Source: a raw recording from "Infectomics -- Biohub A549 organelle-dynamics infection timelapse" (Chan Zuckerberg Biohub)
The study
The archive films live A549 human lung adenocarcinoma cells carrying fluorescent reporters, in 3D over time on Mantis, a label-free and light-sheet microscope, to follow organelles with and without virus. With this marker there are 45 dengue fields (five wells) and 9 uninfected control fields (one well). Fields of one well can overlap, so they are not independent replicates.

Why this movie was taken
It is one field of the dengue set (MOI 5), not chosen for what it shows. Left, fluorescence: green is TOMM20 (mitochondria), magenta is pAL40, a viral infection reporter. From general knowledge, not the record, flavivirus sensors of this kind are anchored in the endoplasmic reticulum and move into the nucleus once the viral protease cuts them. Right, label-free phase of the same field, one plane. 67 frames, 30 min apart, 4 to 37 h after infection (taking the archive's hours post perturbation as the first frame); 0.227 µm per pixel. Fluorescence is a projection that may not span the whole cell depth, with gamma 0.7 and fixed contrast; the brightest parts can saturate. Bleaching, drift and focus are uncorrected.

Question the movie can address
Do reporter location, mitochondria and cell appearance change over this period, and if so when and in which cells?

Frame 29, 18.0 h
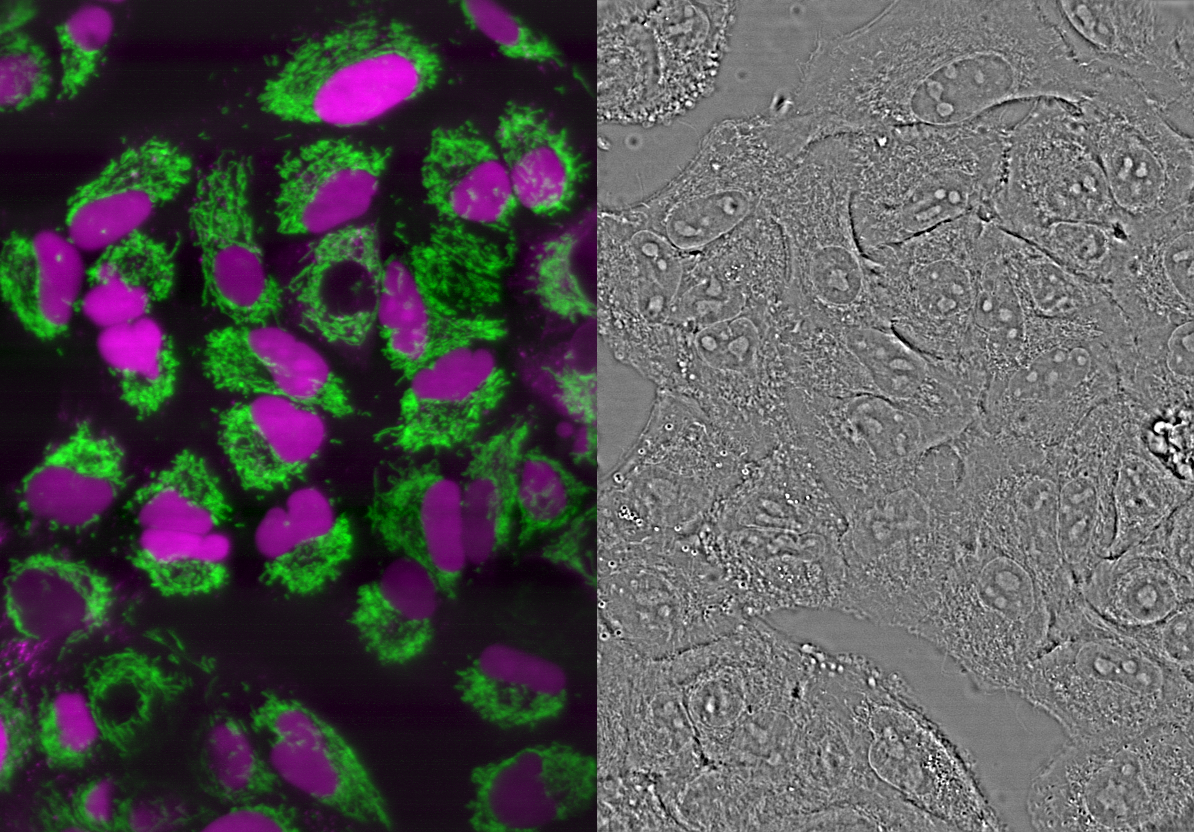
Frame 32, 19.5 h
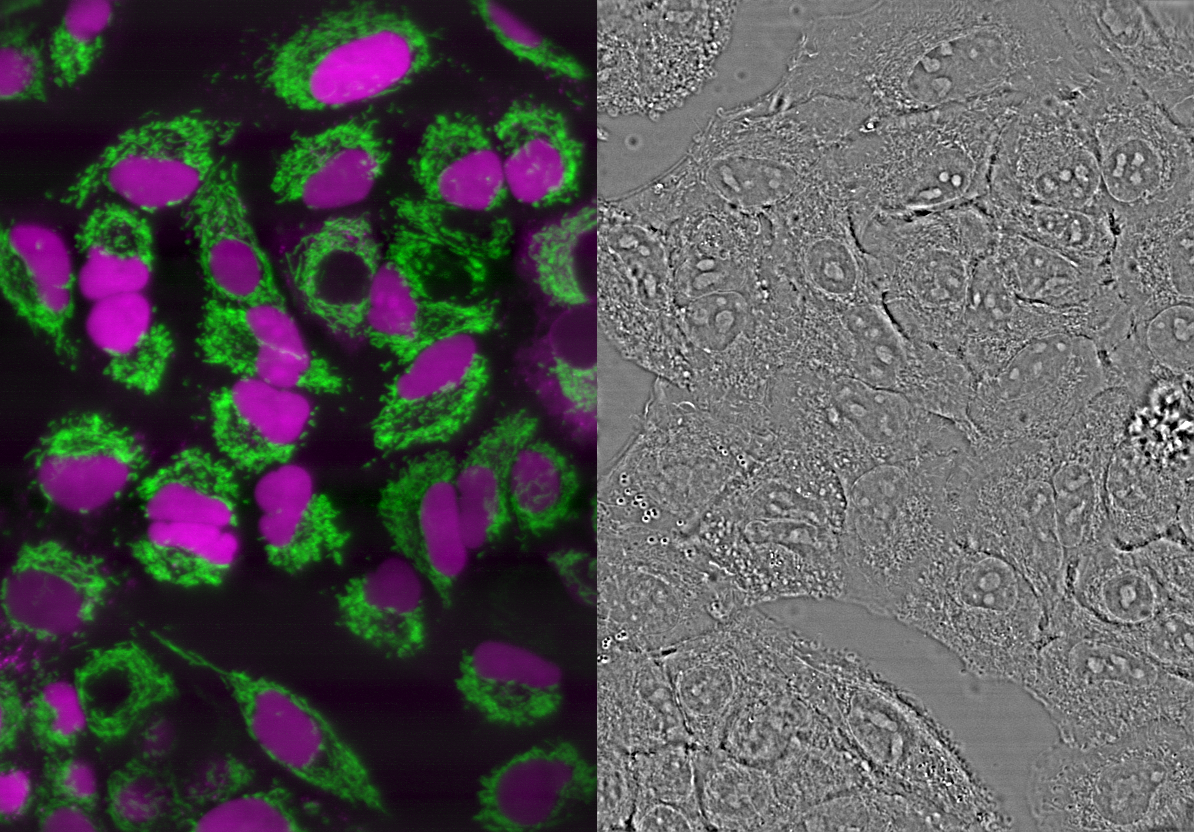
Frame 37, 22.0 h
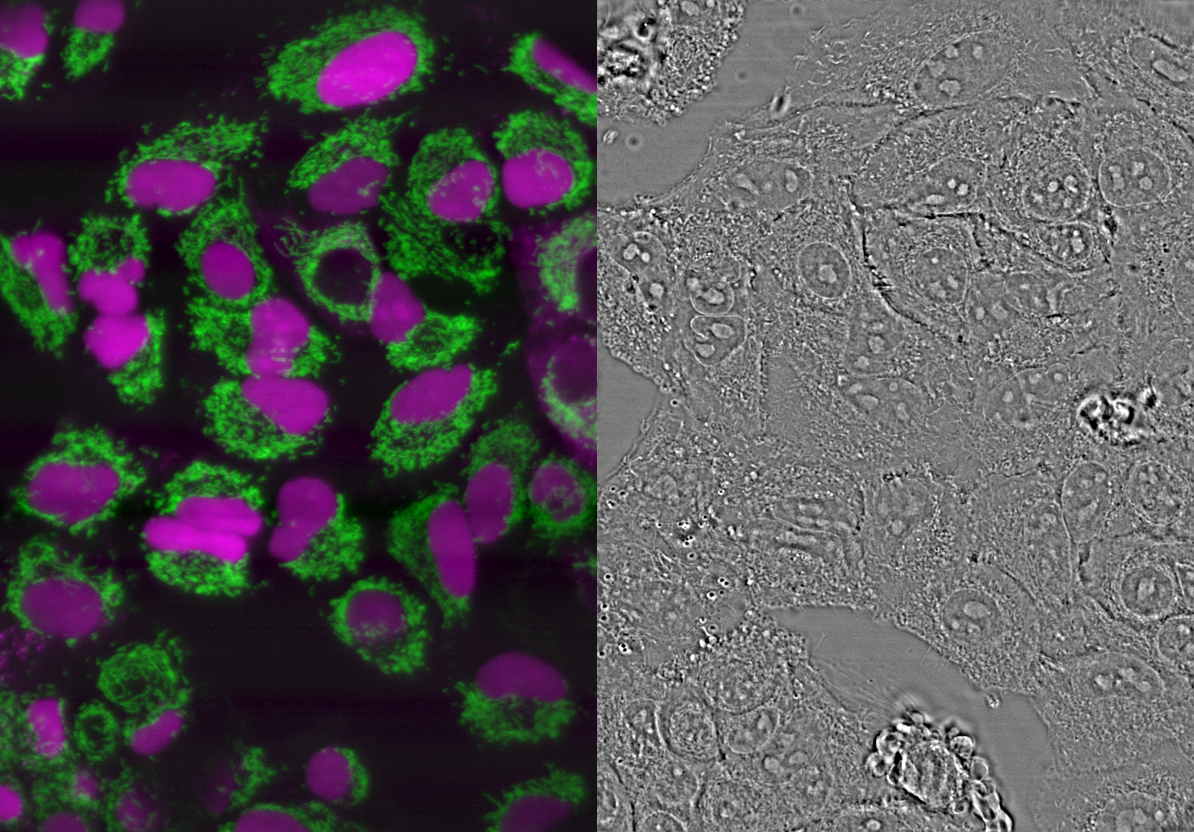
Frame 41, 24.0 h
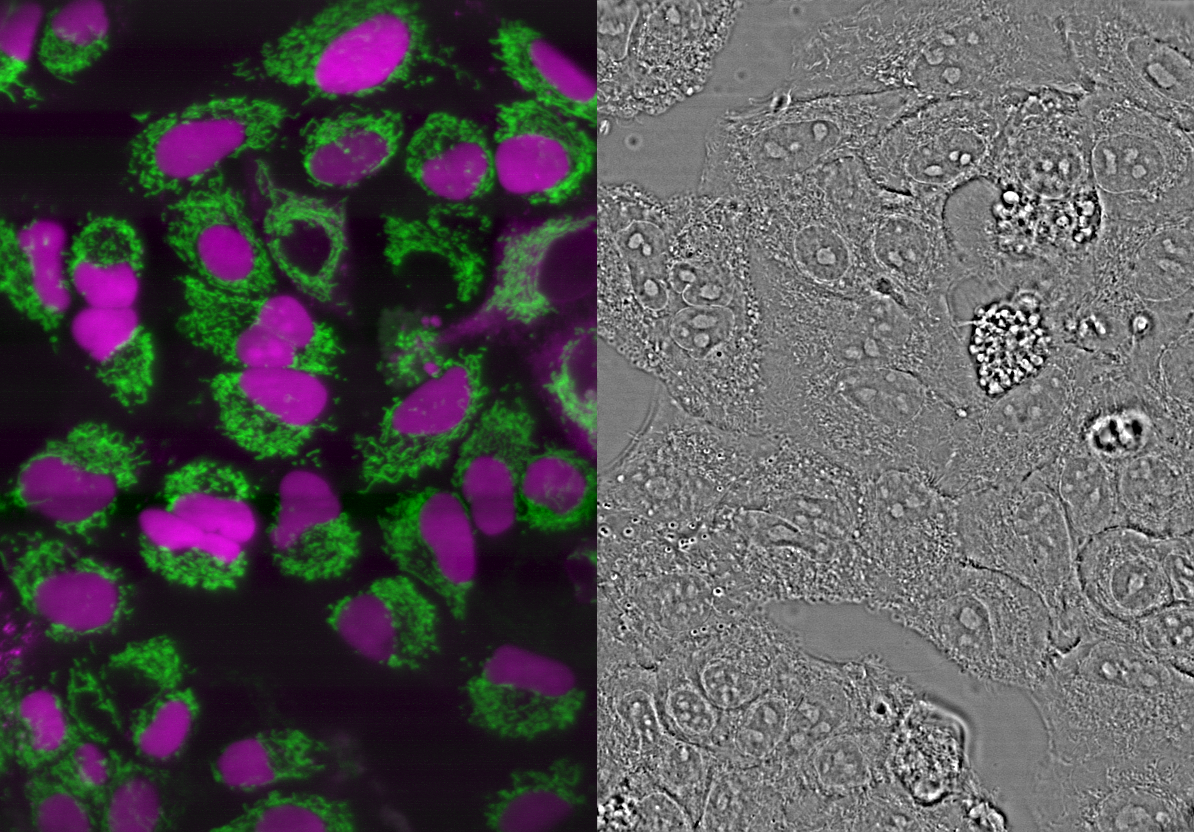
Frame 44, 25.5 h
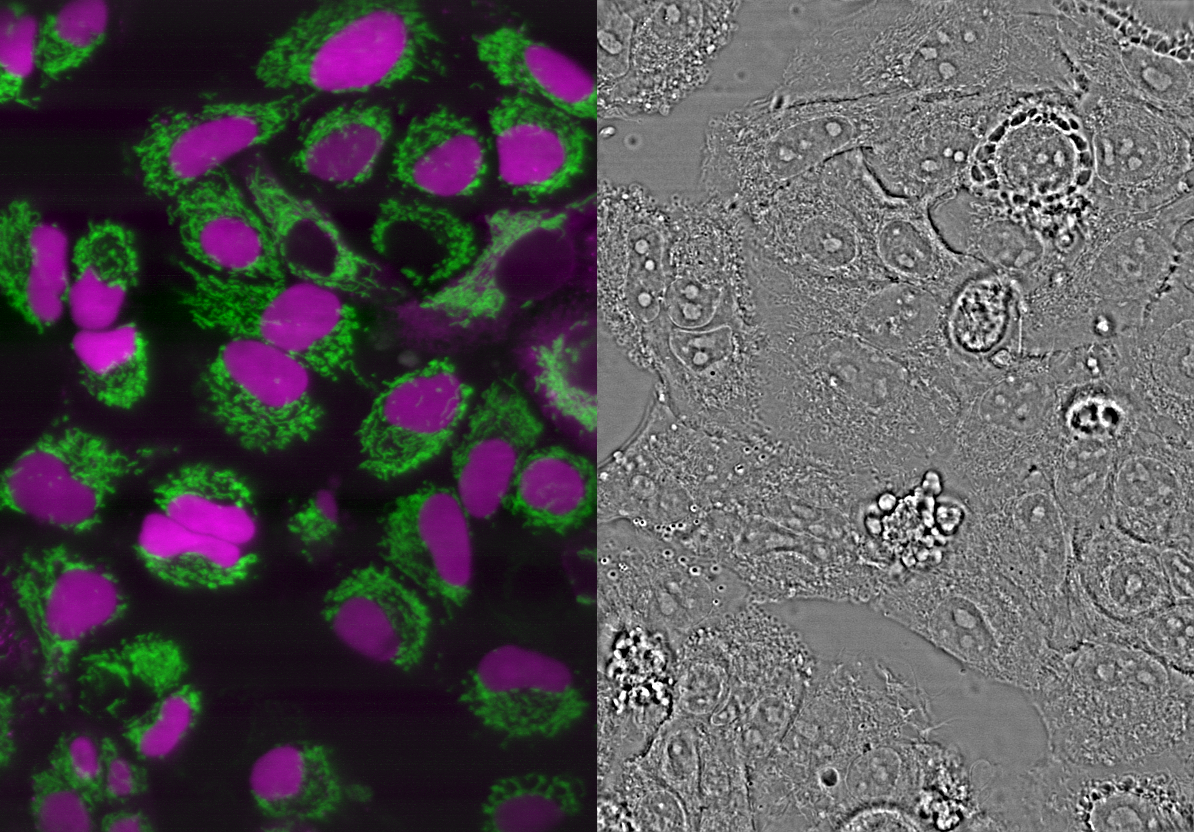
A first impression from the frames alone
A mitochondria-ringed zone beside the nucleus exists hours before vesicles appear at the same place. Seen: from about 18 to 20 h the upper daughter keeps a ring of TOMM20-marked mitochondria around a dark core beside its pAL40-filled nucleus. The core is not the nucleus, because soluble pAL40 does not fill it. At about 28.5 h phase shows a tight cluster of granules or vesicles at roughly this site. In the brightest pair a similar dark core ringed by strongly labelled mitochondria appears at about 31 to 31.5 h, with vesicles in phase, and a nucleus is deformed beside it. Known: flaviviruses rearrange ER into juxtanuclear membrane compartments; the centrosome and Golgi region can also exclude mitochondria. Inference: in these cells vacuolation may grow from a pre-existing juxtanuclear organelle zone, possibly a replication or late endosomal compartment, rather than arise throughout the cytoplasm. The notes treat the vacuoles as late; this zone may be an early stage.

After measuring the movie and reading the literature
Mitochondrial ring not shown to predict vacuoles
In dengue-infected lung cells the mitochondria can ring a poorly labelled zone beside the nucleus, but in the three ringed cells followed only one later had vacuoles at that place, mostly on the rim and for about two hours, so the zone is not shown to be where vacuoles begin.

Dengue builds its replication machinery from the endoplasmic reticulum, usually close to the nucleus, and late infected cells can fill with vacuoles. The first reader proposed that a mitochondria-ringed zone beside the nucleus is where vacuoles later grow. The decisive tests, organelle or viral markers, full depth and blinded scoring of many tracked cells, cannot be run on this record.

The zone can be seen. In the upper daughter it is visible from about 15 h, soon after division, to 37 h. It is not nucleus, since reporter signal there is far below that of the adjacent nucleus. It is poor in mitochondria, not empty, and its contrast is often within the range of random cytoplasm; it is exceptional only around 28 to 29 h.

The link to vacuoles is weak. Of three ringed cells followed, one had vacuoles at the site. In that cell, the upper daughter, they appear at 28 h, peak at 28.5 to 29 h and have largely gone by 30 h. They are denser on the rim than in the core (19 against 12% dark pixels at 29 h), but the core rises too, and the finer radial profile is less clear. In the brightest pair the clear core belongs to the upper cell and stays smooth (0 to 4% dark), while large vacuoles lie in the lower cell and at the side. Against this, the lower cell shows a small unmeasured mitochondria-poor gap by its nucleus before its vacuoles. In well B2 a ringed cell fills in without vacuoles there, and a neighbour vacuolates without an evident ring. Three cells cannot exclude an association.

Rings repeat by eye in both other dengue fields examined, in B2 and B4. In two control fields from one well I recognised no clear pAL40-poor ring, but pAL40-rich juxtanuclear patches poor in mitochondria occur there, and dark control nuclei could hide cores. Dependence on infection is therefore not established.

Perinuclear replication compartment or aggresome is the leading inference, at about even odds. Flaviviruses concentrate endoplasmic reticulum near the nucleus (PMC10754076), and in A549 cells West Nile and Zika replication vesicles cluster on one side of it with gathered mitochondria (PMC13288479). A Golgi or centrosome zone is a close rival.

The projection could hide mitochondria above or below the core, and the single phase plane could make vacuoles seem to vanish if the cell changed height; field-wide sharpness was steady, but local focus was not tested. The record has no paper. What remains new is small: the live timing of the zone in dengue, and one cell in which vacuolation came and went.

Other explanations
(1) Ordinary Golgi/centrosome zone; about 35%. For: follows division, normal in many cells, pAL40-rich juxtanuclear patches in controls. Against: no clear pAL40-poor ring recognised in two control fields, by eye.
(2) Projection or depth effect; about 15%. For: the projection may not span the cell, so mitochondria above or below could be missing. Against: persists over hours.
(3) Vacuole precursor (first reader), overlapping with 1 and the best explanation; about 15% as a general rule. For: upper daughter (1 of 3), where the core is emptiest (0.15-0.17) exactly when vacuoles appear and core dark pixels rise; unmeasured gap before the lower cell's vacuoles. Against: 2 of 3 followed rings without vacuoles there, rim bias, reversal, B2 neighbour. Vacuoles could equally push mitochondria aside.

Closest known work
Nearest: PMC13288479 (opened passages): WNV and ZIKV in A549; replication vesicles, modified ER and aggresome components cluster on one side of the nucleus at the MTOC in a vimentin cage; by 30 hpi mitochondria condense and colocalise with the cluster. Same: cell line, juxtanuclear zone, mitochondrial gathering. Differs: fixed cells, WNV/ZIKV, mitochondria colocalised and not described as a ring; ring here from about 15 h, earlier. Left as new: live timing in dengue and the fate of the zone in three cells.
PMC10754076 (opened passages): flaviviruses concentrate ER into perinuclear main replication compartments, live SIM of ZIKV in HeLa from 16 hpi; DENV said to do the same (Figure S2B-E, not viewed). No mitochondrial ring or vacuole link in the passages read.
PMC12968617 (abstract only): vimentin cage in DENV and ZIKV infection. PMC8435300 (abstract only): ZIKV viral factories. Cortese et al. 2017: seen only as a reference in a check, not opened.

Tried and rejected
The dark-pixel map also picks up debris, dead cells and edges; used only to find sites. Whole-frame sharpness does not jump at frames 49-52, which does not test local focus. Not done: automated core count against controls (nuclei and cores cannot be separated by pAL40 there), blinded scoring, tracking of all ringed cells, measurement of the lower cell's early gap and of the B2 cells. Core positions were hand-placed and refined to local minima, which lowers the ratio.

